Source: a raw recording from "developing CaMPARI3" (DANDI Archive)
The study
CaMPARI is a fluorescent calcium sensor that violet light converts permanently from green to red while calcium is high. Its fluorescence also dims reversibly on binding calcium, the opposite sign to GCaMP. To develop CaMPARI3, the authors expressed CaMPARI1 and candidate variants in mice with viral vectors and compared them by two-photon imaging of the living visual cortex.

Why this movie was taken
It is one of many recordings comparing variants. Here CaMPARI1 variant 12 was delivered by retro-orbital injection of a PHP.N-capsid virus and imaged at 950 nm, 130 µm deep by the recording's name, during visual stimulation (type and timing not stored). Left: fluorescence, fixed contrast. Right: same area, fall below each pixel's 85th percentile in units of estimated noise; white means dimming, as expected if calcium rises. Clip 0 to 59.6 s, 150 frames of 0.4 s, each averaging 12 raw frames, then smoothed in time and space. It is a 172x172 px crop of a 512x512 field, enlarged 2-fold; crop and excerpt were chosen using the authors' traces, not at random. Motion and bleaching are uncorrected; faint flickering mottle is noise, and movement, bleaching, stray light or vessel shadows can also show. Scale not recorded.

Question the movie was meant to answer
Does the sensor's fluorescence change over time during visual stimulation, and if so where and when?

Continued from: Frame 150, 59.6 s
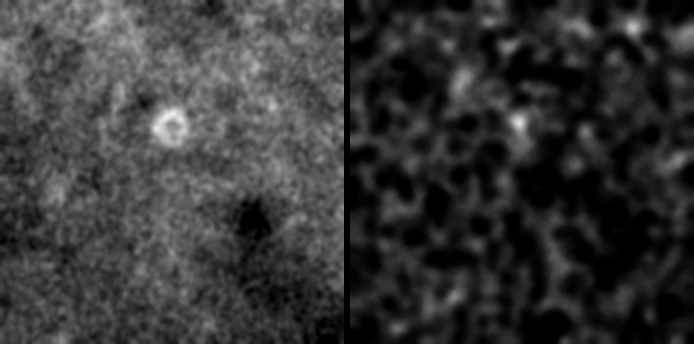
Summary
Upper-layer visual cortical neurons fill their cytoplasm with CaMPARI1 variant 12. When they fire, calcium enters through voltage-gated channels and binds the sensor, which dims; it should brighten again as pumps and exchangers clear calcium. For about 28 s, neither the bright neuron nor its surroundings changed beyond the flicker. A small, weakly labelled structure beside it, probably a dim neuron's soma, then dimmed by about 15% by 30.4 s, stayed dim until about 32.4 s and recovered by about 34 s. It dimmed again from about 55.6 s, by about 10% at 57.2 s, was half recovered by 58.8 s and near baseline at 59.6 s, so repeated calcium rises are the best explanation. The bright neuron dimmed modestly from about 45 s, was dimmest near 48 s and recovered by about 51 s. Rim and nucleus both dimmed, the nucleus more, so a focus shift could explain part or all of it. From about 55 s its soma sagged again by a few percent and did not recover. One neuropil patch dimmed briefly, peaking near 56.0 s, but no coordinated neuropil response appeared. The whole field loses about 2 to 3% after about 36 s following a flat start, which suits slow drift in depth or blood-related shading better than simple bleaching and strengthens the late map background.

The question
The movie answers it partly. Fluorescence does change in time and place: the weakly labelled structure dims and recovers twice, from about 28.8 to 34.0 s and 55.6 to 59.6 s, strongest around 30 to 32 s and at 57.2 s. Recurrence in one place and recovery favour calcium, and the first event had no match in the bright neuron or the field. The second coincided with small changes elsewhere, so uncorrected local movement is not excluded. The bright neuron's dimming at 46.8 to 51.2 s, its sag from 55 s and the 56.0 s neuropil patch are ambiguous; its compact spot at 59.6 s lies over the nucleus rather than the rim. Fluorescence decreases during visual stimulation are known for CaMPARI in some mouse visual cortical neurons [PMC9871923], but without stimulus times or repeated trials none of these changes can be called visually evoked. Because the crop was chosen using traces, it cannot show how common responses are.

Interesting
1. The dim cell had two clear events while its bright neighbour showed only small, ambiguous ones. They may prefer different stimuli, as orientation preferences are intermingled in mouse visual cortex with only weak clustering [PMC5078743], or heavy sensor expression may buffer calcium in the bright cell. I am fairly sure of the difference, unsure of its cause. Test: repeated oriented gratings with motion correction, comparing cells across expression levels.

2. The responding cell is dim even at rest, seen mainly as a curved streak that sinks into the background during each event. It may express little sensor, lie partly out of focus, or have higher resting calcium, which would dim this sensor. Low expression or focus seems likelier; confidence is low. Test: image through depth with a co-expressed calcium-insensitive red protein, then block firing.

3. The events differ in shape. The first built up in about 1.5 s, held for more than 2 s and reversed in about 1.6 s; the second built up in about 2 s, peaked without a plateau and took about 2.4 s to return near baseline. A plateau suggests sustained firing; slow sensor release could set the decay, since CaMPARI1 unbinds calcium more slowly than CaMPARI2 [PMC6202339], though variant 12 may differ. Confidence is moderate for the timing, given smoothing, and low for the cause. Test: cell-attached recording during faster imaging.

